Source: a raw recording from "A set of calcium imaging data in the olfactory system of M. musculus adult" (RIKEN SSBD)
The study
In vivo two-photon GCaMP imaging of sensory neurons, their axon terminals in glomeruli, and mitral/tufted cells in adult mice, comparing activity during nasal airflow and during odors at several dilutions.

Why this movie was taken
It is one trial of a concentration series that also includes a blank, other benzaldehyde dilutions and valeraldehyde; it was not chosen for what it shows and may be uneventful. The mouse is alive and tracheotomized, with artificial sniffing (one cycle per 0.6 s, inferred). GCaMP3, brighter when calcium rises, is in mitral/tufted cells (dendrites in glomeruli, inferred). Odor: benzaldehyde 1:100 (inferred from the file label). Stimulus times are not recorded; onset at about 55 s is inferred from other sampled trials of the series. Both panels show the same 509 x 24 µm strip. Top: fluorescence, gray. Bottom: dF/F against the mean of 48-53 s: black no change, red +30%, yellow +80%, white +150% or more, blue -25%, cyan -50%. 207 frames, 0.106 s apart, each the mean of 3 scans, cover 48.0-69.8 s of a 73 s recording. There is no motion or bleaching correction, so movement or focus drift can also change the colors. No structures are labelled.

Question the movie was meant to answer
Does fluorescence along the strip change around the inferred odor time or with the sniff cycle, and if so where, when and in which direction?

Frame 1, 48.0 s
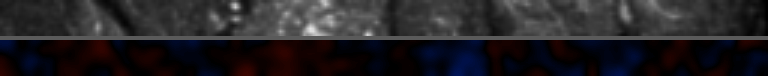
Mitral and tufted cells, the output neurons of the olfactory bulb, are at rest before the inferred odor, with GCaMP3 reporting calcium in what are probably their apical dendrites. Each typically sends one main dendrite into a single glomerulus, where it branches among the terminals of sensory neurons that share one odorant receptor. Those terminals release glutamate; depolarization and spikes then admit calcium into the tuft, while periglomerular and other interneurons inhibit both terminals and tufts. Airflow alone can drive this circuit, since sensory neurons in other work respond to mechanical pressure as well as to odorants, so each artificial sniff may deliver a pulse of input. The experiment asks whether benzaldehyde adds excitation, suppresses ongoing activity or changes its sniff locking, glomerulus by glomerulus.

The strip probably crosses several glomeruli: the most strongly fluorescent stretch, studded with bright puncta, fits a dense dendritic tuft, and the dark oblique band is probably a blood vessel. Calcium is near its baseline mean, with slight excesses in and around that tuft and a modest deficit in a dimmer neighboring territory, the area of the close-up. These small, mixed deviations could be spontaneous or sniff-phase activity, noise or slight movement; one frame cannot separate them.

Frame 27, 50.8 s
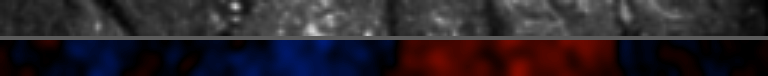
Sniffing alone appears to drive these mitral and tufted cells, with different glomeruli active at different phases of the sniff, several seconds before the inferred odor. The punctate tuft rises and falls repeatedly around its mean and is now below it, while the two dimmer neighboring territories are above theirs, all within about 12%. This arrangement also occurred at 48.4 and 49.0 s, reversed in part at 49.4 s, and matches across moments at similar phases of an assumed 0.6 s cycle. The slight pattern at 48.0 s returned at 49.8 s, so it was probably sniff phase rather than noise.

The two neighbors are not synchronous either: near 50.1 s the nearer one peaks first, and by 50.3 s it has fallen while the farther is only leaving its peak, about 0.1 s later. Uniform changes that stop at glomerular borders, without displacement, favor calcium over movement. Each sniff could act through air pressure or through trace odor in the air. Different receptor input timing, or interneuron inhibition delaying some tufts, could set these phases; the low phases may simply be calcium decay between sniffs.

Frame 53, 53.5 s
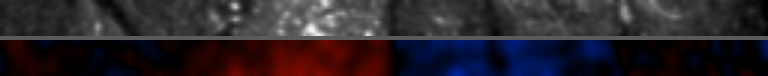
Before the inferred odor, these mitral and tufted cells keep cycling, and the alternation looks like a repeating sequence tied to the sniff. In the punctate tuft, GCaMP3 is above its mean at 51.2, 51.7 and again now, and below it at 52.1 and 52.6. The neighboring territories swing the other way, falling from high at 53.1 to low now.

Folded on the inferred 0.6 s cycle, 51.7 and 53.5 s match closely, as do 50.8 and 52.6 s. The tuft peaks first, then the nearer neighbor about 0.2 s later, then the farther one about 0.1 s after that: at 51.2 s the nearer is back at its mean while the farther is still low. The vessel-side territory and the one past the farther neighbor barely cycle, so sniffing engages only some glomeruli strongly.

Because the baseline averages whole sniffs, dips below it need not mean inhibition. GCaMP3's slow decay also probably blunts the true swings. Receptor timing or interneuron inhibition could set the lags.

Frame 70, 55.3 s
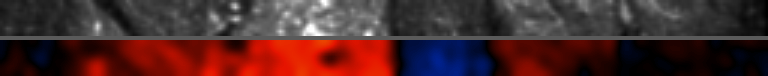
Benzaldehyde has probably just reached the nose, and these mitral and tufted cells answer with a calcium rise in selected glomeruli. Through 55.2 s the sniff rhythm continues, with the punctate tuft modestly high at 53.5, 54.1 and 54.7 s while its dimmer neighbors are low or near their means. At nearly the same phase one cycle later, 55.3 s, the tuft has climbed to nearly 30% above baseline.

The territory toward the vessel, which barely cycled before, rises to about 20%, and the farther neighbor is now high at a phase when it was low. Most of the change develops in about 0.1 s, so a single sniff could have recruited these tufts, probably through odor-evoked glutamate release from receptor terminals. The nearer neighbor is still low, but it was comparably low at 53.5 and 54.7 s, so this is not yet evidence of odor inhibition. Stable landmarks and a sharp border between opposite responses argue against movement. In the blank trial of this series the tuft falls at this moment and the vessel-side cells do not rise, so a change of airflow at valve opening does not by itself explain the excitation.

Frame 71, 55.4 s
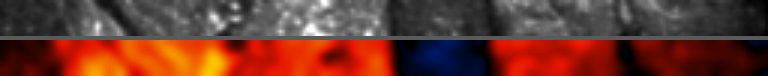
Benzaldehyde now appears to excite a second population of mitral and tufted cells more strongly than the punctate tuft that rose first. Within about 0.1 s, GCaMP3 in the vessel-side territory climbs from about 20% to about 50% above baseline, reaching 70% in places, while the punctate tuft gains little. Their sharp boundary suggests separate glomeruli, with different receptor sensitivities or input latencies. Tissue just across the probable vessel climbs alongside, to about 40%; whether it shares that glomerulus cannot be told yet. So steep a rise probably reflects near-synchronous glutamate release and a burst of spikes in these cells.

The farther neighbor strengthens to about 25%, and the territory beyond it begins to rise. The nearer neighbor stays below its mean but less so, as expected if it is recovering on its usual cycle; active inhibition is not required. Because the strongest response is where sniffing had evoked little, a simple scaling-up of the sniff response is now less likely than odor recruitment. Landmarks hold still, arguing against movement.

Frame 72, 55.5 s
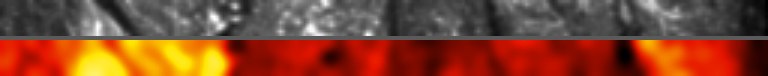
Benzaldehyde's excitation is now reaching more mitral and tufted cells, staggered by glomerulus within one sniff. At the edge beyond the vessel, GCaMP3 jumps from near baseline to about 30% above it in 0.1 s, and the tissue between there and the vessel doubles to about 75%. The territory past the farther neighbor climbs to roughly 40%, and the vessel-side cells reach about 70%, with 90% in places. The edge signal does not simply fade with distance from its strong neighbor, so scattered light is unlikely to explain it all. Later recruitment could reflect weaker receptor affinity, slower odor arrival or inhibition that delays spiking.

Meanwhile the punctate tuft and farther neighbor fall to about 20%. The tuft's early peak fits its sniff phase, and calcium clearance could suffice, though interneuron inhibition may hasten it. The nearer neighbor crosses above its mean, supporting cyclic recovery rather than sustained inhibition. The farther neighbor instead turns down about 0.2 s before its usual peak, so the odor has either advanced its timing or begun to suppress it. Landmarks stay in place, so movement is unlikely.

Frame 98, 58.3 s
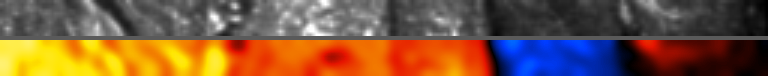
Benzaldehyde now suppresses one population of mitral and tufted cells while exciting its neighbors. The farther neighbor drops below its mean by 55.8 s, is about 17% down by 56.5 s and then holds at 20–22% down with no detectable sniff rhythm. So quick a fall to a flat level, with landmarks and glomerular borders fixed, does not look like focus drift. Interneurons driven by active glomeruli could silence it, but in other imaging mitral/tufted suppression nearly always came with reduced glutamate input (PMC8059884), so lost receptor drive is at least as likely.

The edge cells exceed 150% in places by 56.5 s, right up to the vessel, and their sniff peaks then ease. They peak about 0.3 s after the vessel-side cells, so the vessel probably separates two glomeruli.

The punctate tuft and nearer neighbor alternate on raised calcium: the tuft reaches about 40% at 55.8, 56.4, 57.0, 57.6 and 58.3 s and sinks to 5–15% between, when the neighbor peaks near 80%. That neighbor now trails the tuft by more than its pre-odor 0.2 s, so odor has also shifted its timing. The territory past the suppressed one pulses to 77% at 56.2 s but only about 30% by 57.9 s, probably through adaptation or growing inhibition.

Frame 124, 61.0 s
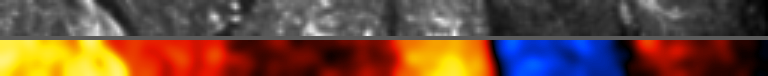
Benzaldehyde's effect is now sustained, and the excited mitral and tufted cells follow each sniff in two groups that are roughly opposed in phase. The punctate tuft and vessel-side territory peak together at 58.3, 60.1 and 60.6 s, at about 50% and 65–70%. The nearer neighbor and edge cells are stronger at 58.7, 59.2 and 61.0 s, about 0.3 s later, when the tuft has fallen to 10–20%. Opposite timing across the vessel strengthens the case for separate glomeruli; receptor latency or interneuron inhibition could set it.

At matching phases, the edge cells weaken from about 90% at 58.3 s to 60% at 60.1 s, and the nearer neighbor's peaks slip from about 75% to 65% while its troughs deepen. The tuft's peak instead grows slightly and the vessel-side peak holds, suggesting glomerulus-specific adaptation or growing inhibition rather than odor loss everywhere. The territory past the suppressed one also cycles, on a slowly falling level.

The farther neighbor stays about 21% down with no measurable rhythm, consistent with lasting inhibition or lost receptor drive.

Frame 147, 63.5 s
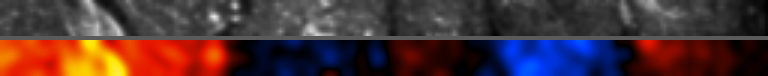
Odor delivery probably ends in this interval, near 61.2 s, about ten sniffs after onset, and the populations it excited part ways. Until 61.1 s each group of mitral and tufted cells repeats its previous cycle closely. Then the edge cells, the nearer neighbor and the territory past the suppressed one jump 15–40% above where they stood one cycle earlier. The blank trial of this series also changes abruptly at this moment, which points to a switch of the air stream.

The nearer neighbor holds its highest level since the first sniffs, about 85%, at 61.6–61.7 s, then collapses to about 20% by 62.3 s and approaches its pre-odor mean by 63.5 s. The outer edge cells fall from 95% to 40% between 61.7 and 62.1 s, those beside the vessel much less. Such steep losses after several steady seconds fit withdrawn receptor input better than slow adaptation; the brief surge could be an altered airflow or a release from inhibition.

The vessel-side cells still pulse to about 65% through 63.1 s, perhaps because higher-affinity receptors outlast the others as odor clears. The punctate tuft drops from pulses near 50% to about 22%, dipping slightly below its mean between. The farther neighbor stays about 20% down, so its suppression outlasts the probable odor.

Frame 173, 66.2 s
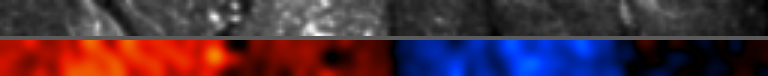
The nearer neighbor's mitral and tufted cells now pass from excitation into suppression, joining the farther neighbor, in the seconds after the probable odor end. GCaMP3 there is near its mean at 63.9 s, falls below it from 64.1 s and is about 12% down at 64.8 s and 15% by 66.0 s. At 65.2 and 65.8 s it stays low at a phase when sniffing alone had raised it, and only a faint rhythm remains, so this is not simply a trough between sniffs. Receptor neurons adapted by the odor may release less glutamate than before it, or interneuron inhibition may persist. Focus drift is less likely, with landmarks steady and the adjoining tuft still pulsing beyond a sharp border.

The punctate tuft swings from about 20% up at 64.8 s to its mean or slightly below at 65.2–65.3 s, close to its pre-odor swing and phase. The territory past the suppressed pair also cycles near its mean. The vessel-side pulses ease from about 50% to 37%, while the edge cells beside the vessel still peak near 60% at 65.2 and 65.8 s without clear decline. The excitation that remains is therefore glomerulus-specific, as expected if odor clears unevenly or some receptors stay active.

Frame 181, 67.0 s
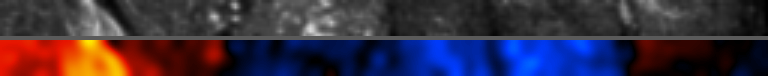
The vessel-side mitral and tufted cells now respond mainly in brief sniff-locked pulses, with a small residue of calcium between them. GCaMP3 there falls from 30–35% above baseline at 66.2 s to about 16% at 66.5 s, recovers to about 30% within about 0.1 s, then drops to about 11% by 67.0 s. Successive peaks, about 37% at 66.1 and 30% at 66.7 s, and the deeper trough suggest that their drive is still weakening. The punctate tuft pulses with these cells, from about 20% to slightly below its mean, close to its pre-odor rhythm.

Across the vessel, the edge cells beside it follow the opposite phase, reaching nearly 60% at 66.4 s and again at 67.0 s, with no loss between those pulses. Fading is therefore glomerulus-specific, perhaps from adaptation, inhibition or differing receptor affinity as odor clears. The nearer and farther neighbors stay about 16% and 21% down, the farther without any sniff rhythm and the nearer with almost none, as expected if inhibition persists or receptor drive is lost.

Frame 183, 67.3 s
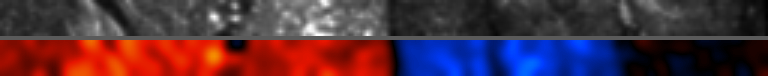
A new sniff has just re-excited the vessel-side mitral and tufted cells and the punctate tuft together, so the response left by benzaldehyde still rides on airflow. Within about 0.2 s, GCaMP3 in the vessel-side cells climbs from about 11% to roughly 30% above baseline, and the tuft goes from slightly below its mean to nearly 25% above. The tuft's rise falls at its pre-odor sniff phase, whereas the vessel-side cells barely cycled before the odor, so their pulse probably still reflects glutamate release sensitized or driven by residual odor. The pulse matches the one before it, so their drive is no longer clearly falling.

Across the vessel, the edge cells fall from nearly 60% to about 33% beside it, again in the opposite phase; calcium clearance between bursts could suffice. The nearer and farther neighbors stay about 18% and 21% down beside the rising tuft, which favors glomerulus-specific inhibition or lost receptor drive over focus drift. The territory past them slips back to its mean.

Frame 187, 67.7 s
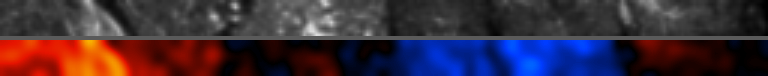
Each sniff still drives two sets of mitral and tufted cells in sequence: the punctate tuft and vessel-side cells quiet down, then the edge cells across the vessel fire. GCaMP3 in the tuft drops from nearly 25% above its mean at 67.3 s to slightly below it at 67.6 s, while the vessel-side cells decline to about 13%, still above baseline. Both fall progressively, as expected if calcium is cleared after a burst, though inhibition could hasten it.

The edge cells ease until 67.4 s and recover by 67.5 s, then jump within about 0.1 s to nearly 50% beside the vessel, a little below their level one cycle earlier at 67.0 s. So steep a rise suggests near-synchronous spiking, probably from later receptor input or release from inhibition. The territory past the suppressed pair rises to about 5% with them, so it may still receive weak sniff-timed drive.

The nearer and farther neighbors stay about 15% and 21% down through both phases, consistent with sustained inhibition or lost input.

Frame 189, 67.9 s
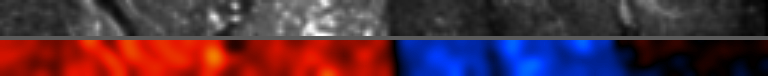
The next sniff has re-excited the punctate tuft and vessel-side mitral and tufted cells together, one inferred cycle after their burst at 67.3 s. Most of the rise comes within about 0.1 to 0.2 s: GCaMP3 in the tuft jumps from near its mean to about 20% above it, and the vessel-side cells go from about 13% to 23%, then 32%. The abrupt, shared onset probably reflects near-synchronous glutamate release and spiking. These pulses match the previous ones, so neither population is measurably losing its drive now.

Across the vessel, the edge cells fall from nearly 50% to just under 30% beside it as the others rise. Calcium clearance could suffice, though inhibition recruited by the newly active glomeruli may help. Their trough is the same as in the previous cycle.

The territory past the suppressed pair returns to its mean. The nearer and farther neighbors stay about 18% and 21% down, unmoved by the sniff that drives the adjoining tuft.

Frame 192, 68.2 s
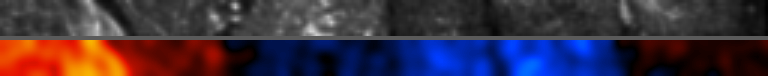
The odor-altered circuit repeats its two-step sniff sequence: the punctate tuft and vessel-side mitral and tufted cells quiet, and the edge cells across the vessel fire. GCaMP3 in the tuft falls from just over 20% above its mean at 67.9 s to slightly below it, and the vessel-side cells drop to about 13%.

Both have begun to fall by 68.0 s, before the edge cells jump between 68.0 and 68.1 s, so inhibition triggered by that edge burst cannot have started the decline. Calcium clearance after a brief burst is the simpler cause, although other interneurons could contribute. The edge cells reach just over 50% beside the vessel, at least matching their burst at 67.7 s, so their late drive is holding.

The territory past the suppressed pair edges slightly above its mean with the edge cells, as in the previous cycle. The nearer and farther neighbors stay about 17% and 21% down.

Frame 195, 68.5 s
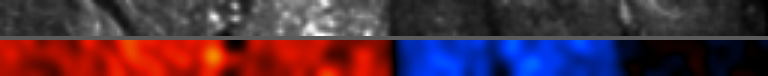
The next sniff re-excites the punctate tuft and vessel-side mitral and tufted cells almost together, one inferred cycle after the pulse at 67.9 s. GCaMP3 in the tuft crosses from slightly below its mean to just above it by 68.3 s, jumps to nearly 25% by 68.4 s, then levels off or slips. The vessel-side cells rise on nearly the same schedule, from about 15% to 30%, so shared sniff-timed glutamate release probably drives both.

Across the vessel, the edge cells drop from just over 50% to 20–25% beside it, mostly after that rise has begun. This order would allow inhibition recruited by the active glomeruli to hasten the fall, but calcium clearance could suffice.

The nearer and farther neighbors stay about 17–20% and 21% down, while the territory past them returns to about its mean, again without following the tuft's pulse.

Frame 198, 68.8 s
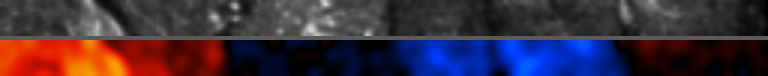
The sniff cycle completes again: the punctate tuft and vessel-side mitral and tufted cells fall quiet, then the edge cells across the vessel fire. The vessel-side cells run slightly behind the tuft: by 68.6 s GCaMP3 in the tuft has lost nearly half of its rise, while the vessel-side cells are still at about 25%, and they reach 17% by 68.7 s. The offset is only a few hundredths of a second, so it could reflect slightly later receptor input or slower calcium clearance rather than longer firing. The tuft ends slightly below its mean, but the vessel-side cells level off near 15%, so some odor-evoked calcium persists between sniffs.

The edge cells begin to rise by 68.6 s and reach nearly 50% beside the vessel by 68.8 s, close to their burst at 68.2 s. The territory past the suppressed pair edges above its mean with them, while the nearer and farther neighbors stay about 17% and 21% down.

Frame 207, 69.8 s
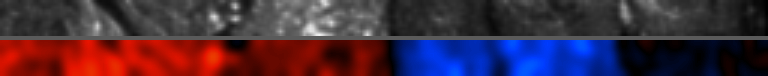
Two more sniffs drive the same sequence, and the mitral and tufted cells end the movie without returning to their pre-odor state. Near 69.0 and 69.6 s, GCaMP3 in the punctate tuft jumps to about 20% above its mean, and the vessel-side cells rise with it. At 69.2 s the vessel-side cells are still at their peak, about 34%, when the tuft has begun to fall; at 69.8 s they hold about 24% while the tuft has dropped to about 13%. The vessel-side cells thus keep their slight lag, whether from later receptor input or slower calcium clearance.

The edge cells still fire in the opposite phase, reaching nearly 50% beside the vessel at 69.4 s, with no clear further decline. The nearer and farther neighbors stay about 17% and 21% down throughout, consistent with lasting inhibition or lost receptor drive; the territory past them is back at its mean, which makes focus drift unlikely. Some 14 s after the inferred onset, and probably 8 s after the odor ended, benzaldehyde has probably left glomerulus-specific excitation and suppression, with sniffing still setting the timing. In the blank trial these territories end within about 6% of baseline.

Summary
Mitral and tufted cells receive glutamate from receptor terminals in their glomerulus, while interneurons inhibit both; GCaMP3 reports the resulting calcium, probably in dendritic tufts. Before odor (48–55 s), sniffing drove calcium swings within about 12% in sequence: punctate tuft, nearer neighbor 0.2 s later, farther neighbor 0.1 s after that. From 55.3 s, probably as benzaldehyde arrived, excitation spread within about 0.3 s: vessel-side cells reached about 70% by 55.5 s, and edge cells exceeded 150% in places by 56.5 s. The farther neighbor rose briefly, then stayed about 20% down and lost its rhythm. Near 61.2 s, probably at odor end, the nearer neighbor surged to about 85%, collapsed by 62.3 s and fell below its mean from 64.1 s; the outer edge cells also dropped steeply. By 67–69.8 s the punctate tuft was near its pre-odor rhythm, vessel-side cells pulsed with it on slightly raised calcium, and edge cells beside the vessel peaked near 50% in the opposite phase. The nearer and farther neighbors were about 17% and 21% down. Receptor input, adaptation and inhibition probably shaped these differences, but calcium in mitral and tufted cells alone cannot separate them.

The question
Largely answered. Fluorescence changes at the inferred odor time in both directions: compare the weak pattern at 48.0 s with excitation at 55.4 s, then excitation beside suppression at 66.2 and 69.8 s. A second change near 61.2 s, shared by the blank and other odor trials, probably marks odor end, so the later states are after-effects. The sniff rhythm precedes odor in the punctate tuft and both neighbors and persists afterward in the tuft, vessel-side and edge cells; 67.3, 67.9 and 68.5 s match, with the edge stronger at 67.7 and 68.2 s. Landmarks shift by less than about 0.1 µm, and the farther neighbor's fall is fast and then flat, so movement or focus drift is unlikely. The blank, imaged at nearly the same place, shows no strong edge or nearer-neighbor excitation and no farther suppression. It is not inert, however: the tuft falls about 30% and nearly loses its rhythm from 55.2 to 61.2 s while the nearer neighbor keeps cycling, and the tuft and vessel-side cells then rebound. The tuft's resting rhythm may therefore partly reflect trace odor in the air. Without stimulus and sniff times or repeats, true latencies remain unknown.

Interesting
1. The nearer neighbor surged, collapsed and became suppressed just after the probable odor end. Adapted receptors may give less drive than before odor, or inhibition may persist; in other work mitral/tufted suppression nearly always came with reduced glutamate input (PMC8059884). The switch is certain, its cause is not. Glutamate imaging there, repeated with GABA receptors blocked locally, would separate lost input from inhibition.

2. Cells on opposite sides of the probable vessel peaked in opposite sniff phases, with the change falling at the vessel itself, suggesting separate glomeruli with different input latencies or inhibitory timing. The alternation is certain; separate glomeruli are very likely. Recording sniff pressure, changing sniff frequency and imaging receptor terminals would test whether timing is inherited.

3. The farther neighbor's sniff rhythm fell from about 8% to under 0.5% beside a tuft that kept its own, and stayed lost for some 8 s after the probable odor end. Benzaldehyde may block receptor responses to the sniff, or recruit long inhibition. The loss is very likely real, although low calcium could hide small pulses. Voltage imaging with simultaneous terminal imaging, plus longer recovery trials, would distinguish these.

